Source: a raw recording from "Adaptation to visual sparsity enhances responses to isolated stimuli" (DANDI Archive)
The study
The authors image genetically targeted neurons of the motion-vision pathways in the optic lobe of living, head-fixed Drosophila while the fly views light and dark patterns. They ask how these neurons adapt to stimulus sparsity, that is, whether contrast changes are rare and isolated or dense.

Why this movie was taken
It is one of many recordings covering several cell types and flies; nobody chose it for what it shows, so it may be uneventful. It shows L5 lamina neurons (assigned to the ON, or brightening, pathway) expressing GCaMP6f (brighter = more calcium) by a split driver (R21A05AD; R31H09DBD), in a 2-7-day-old female. One plane. Top panel: fluorescence. Bottom panel: difference from each pixel's median in this clip (grey none, white brighter, black dimmer). The clip is one minute, starting 1.0 min into a 15 min recording; 195 frames, each averaging 4 raw frames, about 0.31 s apart at the stated 13 frames/s (the file also carries a conflicting rate of 3). Background is subtracted, the image smoothed, contrast fixed. Which stimuli were shown, and when, is not recorded. Scale not recorded; the picture may be rotated or mirrored. Speckle is photon noise; paired black and white edges may be tissue motion, faint stripes stray stimulus light.

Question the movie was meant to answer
Does calcium in L5 neurons change while the fly views visual stimuli, and if so when, where and in which direction?

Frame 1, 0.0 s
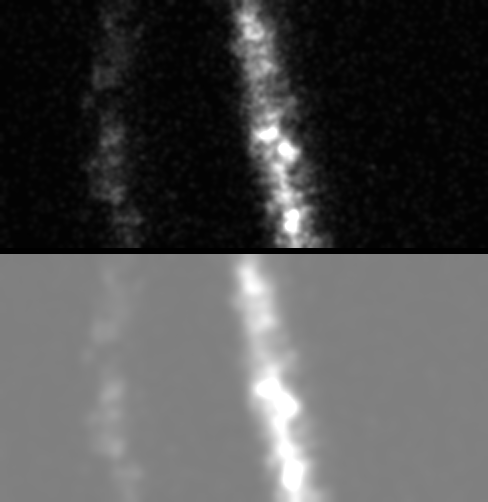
L5 neurons are columnar cells, roughly one per point of the fly's visual map, that send an axon from the lamina into the medulla and branch in separate layers. The two fluorescent bands are probably two of these arbor strata cut side-on, with neighbouring columns lined up along each. In other work, L5 terminals occupy layers M1/M2 and M5; which band is which cannot be told here. L5 lacks major direct photoreceptor input and relies heavily on L1, which is inhibited by light and releases glutamate. Brightening could therefore relieve L5 of inhibition, letting its terminals depolarise, admit calcium and release acetylcholine onto medulla neurons. GCaMP6f reports that calcium, and the recording probes how it follows contrast changes.

The L5 terminals begin in a raised calcium state: nearly the whole stronger band lies above its clip median, most of all at a few compact spots that may be individual columns' swellings. The weaker band is raised too, only slightly in absolute terms, as its low fluorescence would predict. One-sided brightening without matching dark edges argues against sideways motion, though a focus shift remains possible. Such shared elevation suggests a drive common to many columns, perhaps a broad visual stimulus, but its onset and cause are unseen.

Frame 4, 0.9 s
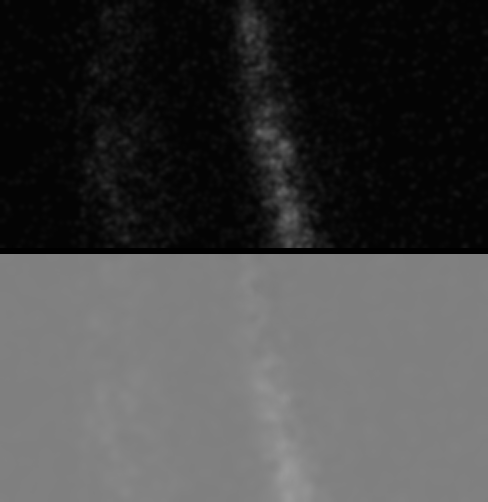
The L5 terminals are clearing the calcium they began with. Both strata dim together and stepwise, with the largest drop in the first 0.3 s and a slower fall after that, so by 0.9 s the columns are close to their clip median. This suits a drive that has been withdrawn: as the terminals repolarise, voltage-gated calcium channels close, and pumps and exchangers remove the calcium. The fall visible here probably also includes GCaMP6f's own unbinding, which takes a few tenths of a second, so calcium itself may have dropped faster.

The compact hotspots fade largely in place, which supports a real calcium decline over sideways drift. Some blurring of detail leaves a small focus shift possible. One end of the strong stratum nears its median before the other, which stays slightly raised, perhaps because those columns were driven harder or later. Dimming that restores L1's glutamate release, the end of a bright stimulus, or adaptation could each explain the decay.

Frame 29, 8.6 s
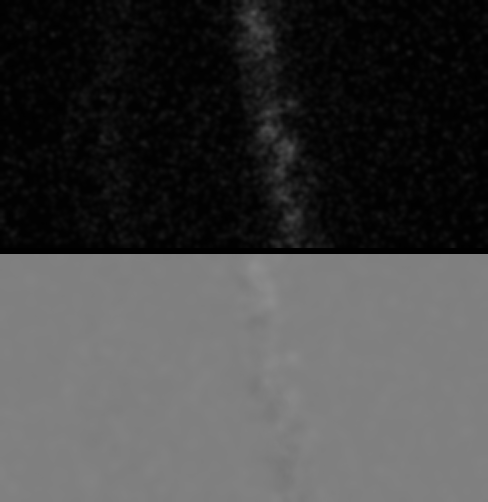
The L5 terminals finish clearing their calcium, then hold it low for at least five seconds before it begins to recover. By 2.2 s the whole strong stratum lies below its clip median and stays there through 7.4 s, while the weak stratum is barely visible. The median is therefore not a resting level, and the columns were still well above their floor at 0.9 s. A steady, shared low suits terminals with few open calcium channels, perhaps held down by glutamate from L1 during darkness or an unchanging scene.

At 8.6 s the strong stratum brightens again along its length, back to about its median, most clearly at the end that cleared first earlier. Fine dark and bright flanks indicate slight tissue movement too, but a shift alone would not lift the whole stratum. Renewed calcium entry is likely; the weak stratum shows little rise. Speckle also increases outside the arbors, possibly stray stimulus light, so a brightening stimulus is plausible but unconfirmed.

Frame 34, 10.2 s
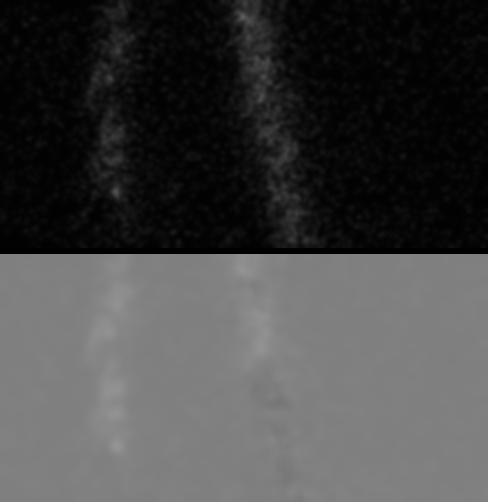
L5 arbors of the weaker stratum begin a calcium response while the stronger stratum has barely stirred. They are near silence through 9.2 s, emerge at 9.5 s and climb through 9.8 to 10.2 s, reaching about four times their clip median over most of their length; the third toward one end rises later and less. In the stronger stratum, calcium is also rising at the end that leads in the weak one, though modestly, while its opposite half stays slightly below its median.

A rise ordered the same way along both strata suggests a drive entering the fly's view from one side. The arbors cut at the two levels may belong to columns looking at slightly different points, so a moving feature could reach one level first. Different local inputs or calcium channels are another possibility. The strong stratum has also lost its beaded swellings, so the plane may have shifted in depth, but a single shift would not readily spread along the weak stratum in column order.

The rise at 8.6 s, to about twice the floor, did not build: the strong stratum hovered near or just below its median through 9.5 s. If it was calcium, it was a small response that ended.

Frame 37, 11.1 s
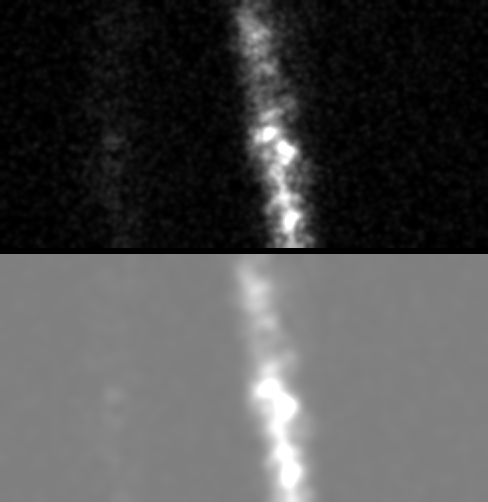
A strong calcium response now sweeps through the L5 terminals of the stronger stratum, column after column. At 10.5 s calcium surges first at the end that was already above its median at 10.2 s. By 10.8 s most of the stratum is well above median, with two swellings mid-stratum glaring. At 11.1 s the mid-stratum and far-end columns are brightest while the leading end is already dimming, so each column's response is brief. Onset crosses the visible columns in about 0.4 s.

Because columns map neighbouring points in space, this order suggests a light edge or bar moving across the fly's view, relieving successive columns of L1's inhibition, though the stimulus is unrecorded. Refocusing probably contributes, since beaded swellings have sharpened again, but a single shift would not readily explain one end falling as the other climbs.

The weak stratum takes part, but earlier. It peaks at 10.5 s, about half a second ahead of the strong one, and has fallen to about twice its median by 11.1 s, its last-reached columns fading latest. Its rise at 10.2 s was therefore probably the front of this same sweep. If the two levels in this plane belong to columns with offset views, a moving feature would reach them at different times; faster local calcium entry in the weak arbors is an alternative.

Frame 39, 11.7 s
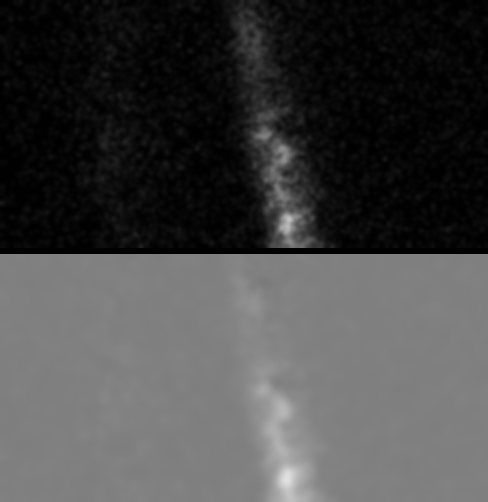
The L5 terminals of the stronger stratum are now shutting their response down, in the same column order in which it arose. The leading end has lost most of its signal by 11.4 s and is almost back to its median by 11.7 s. The mid-stratum swellings, at least as bright as the far-end swelling at 11.1 s, lose between a third and a half of their excess by 11.4 s while the far-end one still glares; it fades last and remains the brightest at 11.7 s. This reversal supports a travelling drive, since uniform decay from a shared peak would have kept the ranking, although columns could also differ in how fast they clear calcium.

Calcium entry has probably ended in the leading columns, leaving extrusion and GCaMP6f unbinding to set the fall over a few tenths of a second. The swellings dim largely in place, which favours calcium clearance over loss of focus, though slight movement persists. The weak stratum, which responded first, is nearly back to its median.

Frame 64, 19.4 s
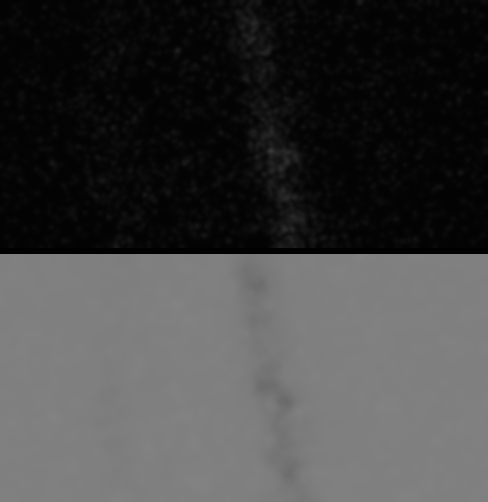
The L5 terminals have finished clearing the calcium from the travelling response and returned to a low, quiet state. By 12.9 s the whole stronger stratum is below its clip median, including the far-end columns still bright at 11.7 s, and it stays there without interruption through 19.4 s. The lag between columns has vanished, so they have reached a common floor much like the earlier lull, less than a tenth of the response's peak.

The deepest deficits sit at the swellings that had glared, as expected where more GCaMP6f-filled terminal is packed together. Their matching positions argue that calcium, rather than a lasting shift in focus, sets this low state. Probably few calcium channels are open, with L1's glutamate again restraining L5. The speckle outside the arbors, a rough guide to stray screen light, is also at its lowest from about 14 to 18.5 s, which fits a dark screen, though adaptation could also contribute.

The weak stratum is dim but measurable, and it too settles at the floor it held in the first lull, so both arbor levels rest together.

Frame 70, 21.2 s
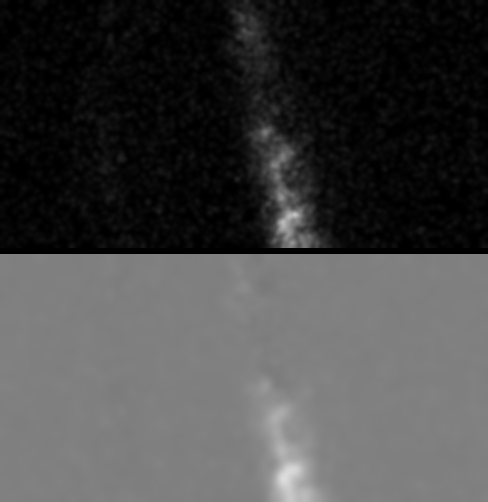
The L5 terminals leave their quiet state and load calcium again, but mainly in the columns from mid-stratum to one end of the stronger stratum. These stay low through 20.0 s, pass their median by 20.3 s and climb through 20.9 s; at 21.2 s the swellings near that end are still rising while the mid-stratum ones have levelled off or begun to dim. The other half recovers only to about its median.

Such regional strength fits a brightening confined to part of the fly's view, relieving those columns of L1's inhibition. The responding columns rise nearly together, so a sweep is less clear than before, though the late shift in peak could mean a moving or spreading drive. GCaMP6f can rise faster than this, so calcium entry probably continued for most of a second. Slight movement shows as paired edges but cannot explain so large a one-sided gain.

The weak stratum shows no clear rise, again leaving the two levels apparently unequal.

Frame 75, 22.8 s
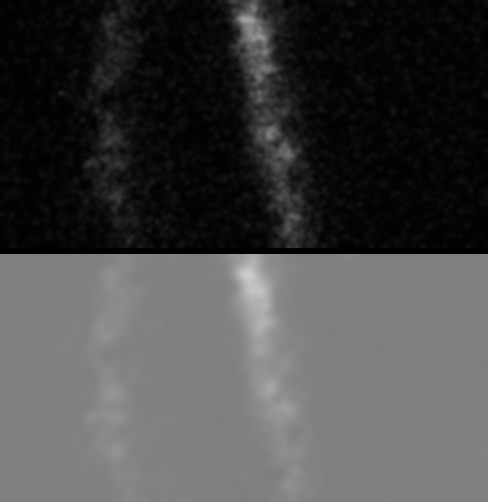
The L5 terminals carry a second strong calcium response along the stronger stratum, now plainly a sweep, and it runs opposite to the first. The columns that peaked last at 11 s surge first, by 21.5 s, then two mid-stratum swellings at 21.8 s, and at 22.2 s the end that led the first sweep. The columns that began this response are then already fading, and by 22.8 s the end reached last is the most strongly raised. The partial rise at 21.2 s was the early phase of this sweep. A bright edge or bar crossing the fly's view the other way would explain the order, though the stimulus is unrecorded. Fixed differences in speed between columns would not, since the same columns were last before and are first now.

The weak stratum joins late, from the same end as the strong one: faintly at 21.8 s, through half its length at 22.2 s and throughout by 22.5 s, and it stays raised as the stronger one falls. It now lags by about 0.6 s, whereas it led by about 0.5 s in the first sweep. A slow local calcium process would make it late every time. Offset viewpoints between the columns cut at the two levels explain the switch better, because a feature moving one way reaches one level first and, moving back, the other.

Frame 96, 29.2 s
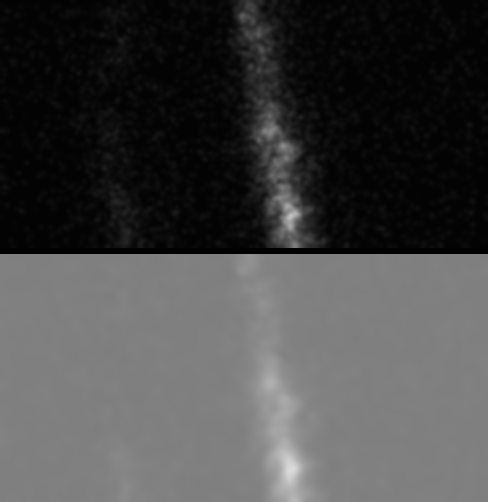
The L5 terminals clear their second response, rest for several seconds, then load calcium for a third time. Clearance keeps the column order of the second sweep: at 24.0 s the half that led it is already below its median in the stronger stratum, while the end reached last is still slightly raised after pausing in its fall at about 23.7 s. By 24.9 s all of it is low. The weak stratum loses its signal over the same time, so its late rise was transient too. Through 28.6 s both strata sit near their floor, probably with L1's glutamate restraining L5 again.

From 28.9 s calcium jumps along the whole stronger stratum, and by 29.2 s it is highest in the columns that led the second sweep and lowest toward the other end. This looks like the early phase of another sweep in the second one's direction, although one view cannot separate timing from strength. The weak stratum lifts faintly at that same leading end only, which supports a real response there following column order, though a tilting focus shift is not excluded.

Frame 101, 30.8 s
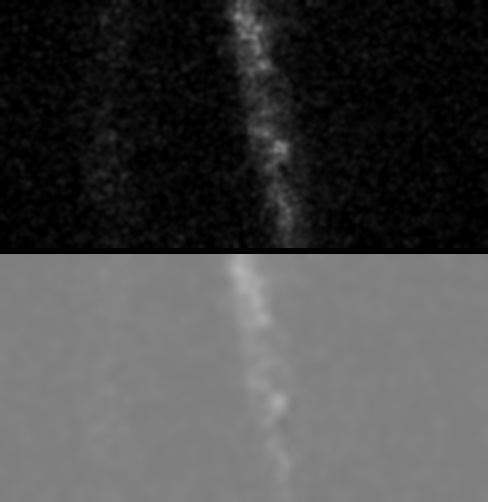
The L5 terminals complete a third sweep, in the column order of the second and opposite to the first, then clear most of its calcium. In the stronger stratum, the leading columns are intensely active by 29.5 s, the mid-stratum swellings peak at 29.8 s, and the end reached last peaks at 30.2 s, when the leading end is already falling. This confirms that the uneven rise at 29.2 s was timing, not just strength; onset crosses the visible columns in about 0.6 s. A third ordered response favours an external drive crossing the fly's view, such as a bright edge relieving successive columns of L1's inhibition, though the stimulus is unrecorded. By 30.8 s only modest calcium remains, highest at the end reached last.

The weak stratum also responds in order: its leading half at 29.5 s, its whole length at 29.8 s, then fading to about twice its median by 30.8 s. Its rise this time is within 0.1 s of the strong one's, after leading by about 0.5 s in the first sweep and lagging by about 0.6 s in the second. The offset therefore changes from one sweep to the next, as expected if the two levels here view slightly different points and the moving feature can travel along different axes. A fixed difference in calcium handling between levels is unlikely.

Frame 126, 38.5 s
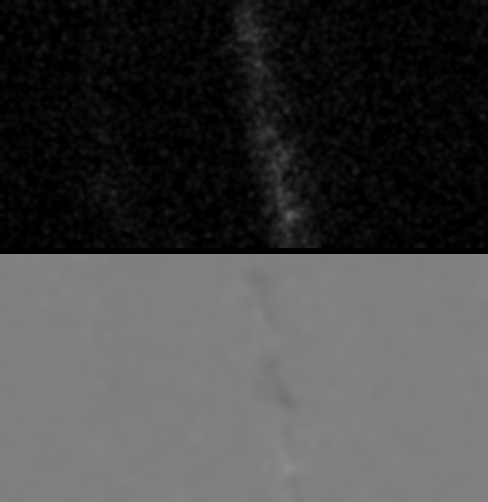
The L5 terminals finish clearing the third response, hold calcium low for about four seconds, then show a small, local response. By 32.0 s the stronger stratum is below its clip median, including the end that was still raised at 30.8 s, and it stays low through 36.0 s. At 36.6 to 36.9 s calcium rises mainly in the two mid-stratum swellings: columns there reach about twice their median and four times their floor, while both ends only recover to about their median. The swellings are already fading at 37.2 s, and by 38.5 s most columns sit near or slightly below median.

So confined a rise suggests a stimulus reaching only those columns' part of the view, or one too weak or slow to drive their neighbours. It stays far below the sweeps and never spreads. Speckle outside the arbors climbs from about 35 to 38 s, so the screen was probably brightening meanwhile, which may have partly relieved L1's inhibition. The modest rise at 8.6 s also came with such an increase. Paired edges at 38.5 s suggest slight movement. The weak stratum shows no clear response.

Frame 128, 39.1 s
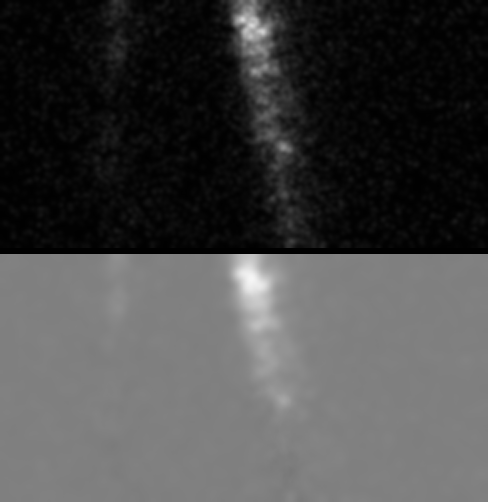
The L5 terminals begin a fourth strong response, from the end opposite to the one that led the second and third, and the same end that led the first. At 38.8 s the stronger stratum is still at or slightly below its clip median. By 39.1 s, the columns that peaked last in the second and third sweeps hold by far the most calcium, about five times their median at the end. The gain falls off through mid-stratum, where one swelling stands out, and is absent at the far end.

A sweep in the order of the second and third is unlikely: calcium in the far columns could hardly have risen and cleared within 0.3 s. If the remaining columns follow, a bright edge is probably crossing the fly's view as in the first sweep, relieving L1's inhibition in that order; a brightening confined to one region would look the same so far.

The weak stratum rises faintly at the same end, so both arbor levels again follow column position. A tilting focus shift remains possible there.

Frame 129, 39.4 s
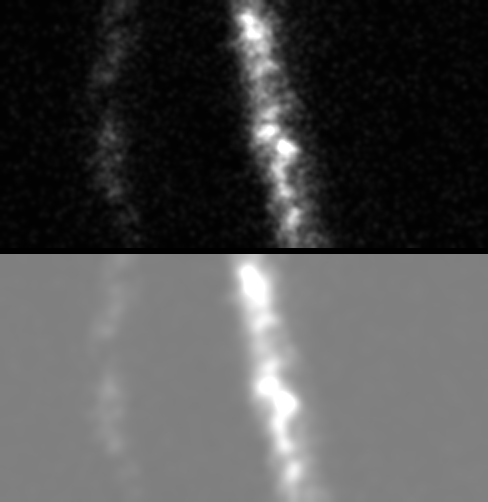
The L5 terminals now load calcium along the entire stronger stratum, as the response spreads from the end that led at 39.1 s. The two mid-stratum swellings jump to glaring, and the columns at the far end, at about their median 0.3 s ago, are now well above it. This argues against a brightening confined to one region and supports a drive crossing the columns in the first sweep's direction, probably a bright edge relieving L1's inhibition in turn.

The starting end has brightened by about another third rather than faded, so only the onset order is established so far; whether peaks and clearance follow is still open. Responding strongly in both orders fits other work placing strong direction selectivity downstream of L5, in T4.

The weak stratum now rises along most of its length, least at the end reached last. Its matching spread makes real calcium entry more likely there than a tilting focus shift, though sharper swellings leave some refocusing possible.

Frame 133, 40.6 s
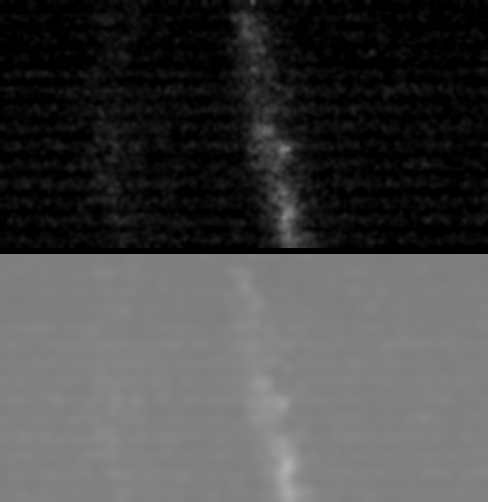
The L5 terminals complete the fourth sweep and then clear most of its calcium in the order it arose. By 39.7 s the end that started this response has already dropped sharply in the stronger stratum, while the mid-stratum swellings still glare and the columns reached last peak. Those columns remain the brightest through the fall at 40.0 s. This settles the question left at 39.4 s: peaks and clearance follow onset, as in the first sweep and opposite to the second and third. The columns that cleared first in those two now clear last, so fixed differences in calcium extrusion cannot explain the order. A bright edge or bar crossing the fly's view in either direction fits best.

The weak stratum fades too, also starting from the end that led, which supports real calcium there; its last-reached columns still hold about twice their median at 40.6 s.

Between 40.3 and 40.6 s the decline slows, leaving a modest excess at the last-reached end. Stripes appear outside the arbors for the first time at 40.6 s, and speckle roughly doubles from a low level. They suggest that stray stimulus light has just stepped up, although the L5 terminals have not yet visibly responded.

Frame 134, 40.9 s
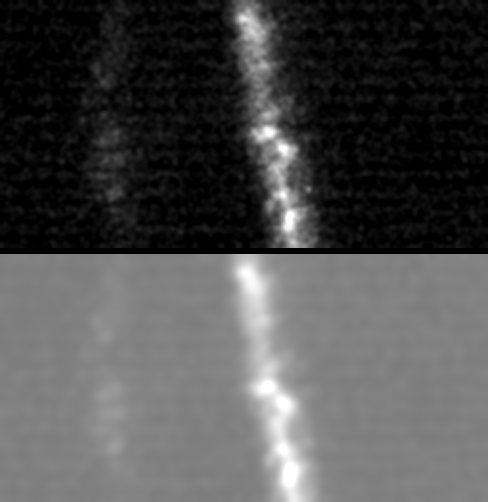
The L5 terminals fire up again within about 0.3 s of the stray light stepping up, loading calcium along the entire stronger stratum together. The end that started the fourth sweep climbs from just above its median to strongly raised, while the mid-stratum swellings and those near the opposite end become brightest. That opposite end began with a modest excess, so its lead is partly inherited, and no travel order can be read. The stripes outside the arbors remain, and the speckle is stronger than at 40.6 s, so the light that arrived is still on. A screen-wide brightening that relieves many columns of L1's inhibition at once is therefore the likeliest drive, and this is the clearest sign here that L5 responds to light increments. A response this strong only about 1.5 s after the last peak suggests little lasting suppression of calcium entry.

The weak stratum also rises, along its length, so both arbor levels are engaged together. The stray light adds only a few units to the field, too little to explain the gain. Sharper swellings suggest some refocusing, also too little to explain this rise.

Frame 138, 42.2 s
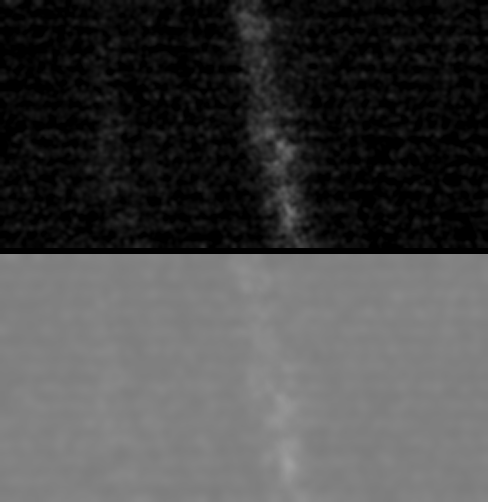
The L5 terminals hold their high calcium briefly, then clear most of it almost together along the stronger stratum. At 41.2 s the end that started the fourth sweep is still about as bright as before, while the mid-stratum swellings and the opposite end dim slightly. The steepest loss comes by 41.5 s, in every column, with a slower fall to about one and a half times the median by 42.2 s.

No clearance wave crosses the columns: the opposite half began brightest and simply stays slightly ahead. This contrasts with the sweeps, where the ranking reversed, and supports the screen-wide drive proposed at 40.9 s. The stripes and speckle outside the arbors stay as strong as at its start, so the light probably remains on while calcium falls. The response is then transient, marking the step in light rather than its level. In other work L1 also responds to a luminance step mainly with a transient decrease, with a smaller sustained part that depends on luminance (PMC8967382), so returning L1 activity could close L5's calcium channels; adaptation within L5 is another possibility. The swellings fade in place, favouring clearance over drift.

The weak stratum fades over the same interval, so both arbor levels shut down nearly together. The lasting excess may reflect weak sustained drive, since stray light adds only a few units.

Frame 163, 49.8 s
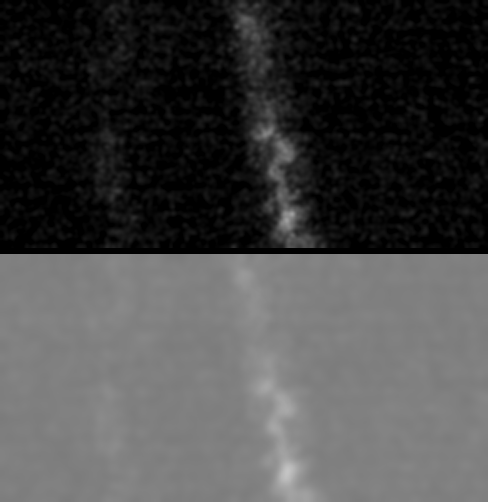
The L5 terminals switch from isolated responses separated by long lulls to repeated calcium loading with little rest. After the broad response the stronger stratum settles slowly to about its clip median by 44.3 s, still twice the floor of the lulls, with a brief sideways shift of the tissue at about 44 s. Calcium then peaks at 45.5, 46.8 and 48.6 s and is climbing again at 49.8 s. Between peaks it falls only to about three times that floor, so entry probably resumes before extrusion is complete. The peaks stay at about half or less of the sweeps' peaks, though they grow over these seconds.

The stripes and speckle outside the arbors stay nearly constant throughout, so total screen light probably does not set these peaks. Frequent local brightening within a patterned or flickering scene, relieving L1's inhibition more often, could explain them; incomplete recovery or adaptation could keep them smaller. A focus shift may add to the raised lows.

All columns rise nearly together, most from mid-stratum to the end that led the second and third sweeps. That may reflect stronger drive or more indicator there, since differences are absolute. The weak stratum lifts with each clear peak, so both levels probably follow the same drive.

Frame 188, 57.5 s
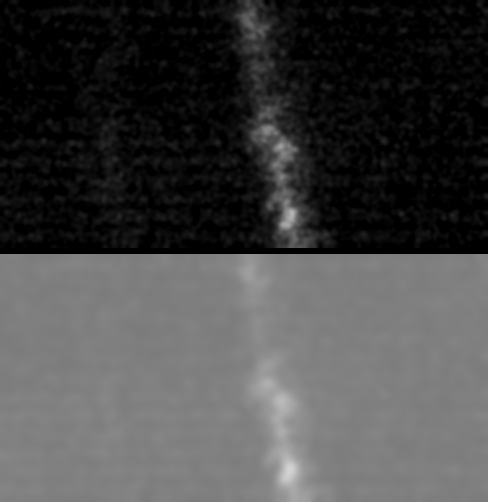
The L5 terminals stay in the repeated-loading regime, rising and falling without resting. Calcium in the stronger stratum is modest at 51.1 s, climbs along its whole length by 52.0 s, rises again at 53.5 s and is highest at 54.2 s, mainly from mid-stratum to the end that led the second and third sweeps. Another peak follows at 55.4 to 55.7 s before calcium sinks to a low at 56.9 s and rises once more by 57.2 s. Clear peaks come roughly every second or two. Even the low views stay slightly above the clip median, so calcium probably re-enters before clearance is complete. The largest peak comes about nine seconds into this regime, so the responses show no steady run-down, although even it is little more than half of a sweep's peak. A slow focus or baseline change could also lift the lows.

The weak stratum brightens with the larger peaks, at 52.0 and 54.2 s, but little at 57.5 s.

Stripes and speckle outside the arbors, probably stray screen light, persist at nearly the same strength whether calcium is high or low. L5 calcium therefore does not follow this measure of screen light; local brightening within each column's view could still drive it, because stray light says nothing about where on the screen it comes from.

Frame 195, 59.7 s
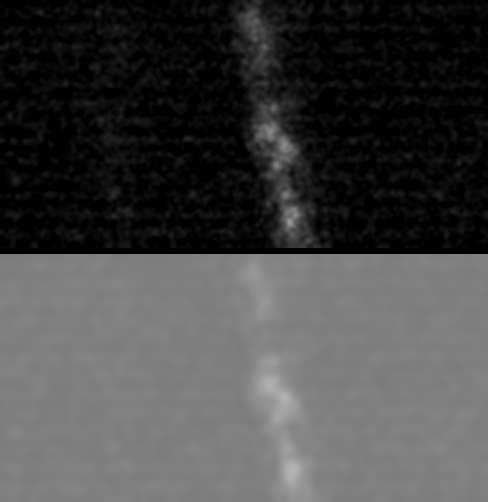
The L5 terminals sustain their calcium load for about a second, dip, boost it once more, then begin clearing it. From 57.5 to 58.5 s the stronger stratum stays clearly above its clip median with only small fluctuations, before a brief dip at 58.8 s. Isolated responses lost most of their signal in about a second, so calcium entry is probably being renewed rather than merely decaying slowly, as frequent brightening relieving L1's inhibition could do. This closer sampling supports the repeated loading inferred earlier.

Calcium is highest at 59.1 s, mostly from mid-stratum to the end that led the second and third sweeps, then falls by 59.7 s to a modest excess. All columns rise and fall nearly together, so no travel order shows. The weak stratum lifts faintly at 59.1 s and fades too, again keeping step with the strong one.

The clip ends with L5 calcium still above median: these terminals respond mainly with transient increases, travelling in either column direction, and later overlap them without resting.

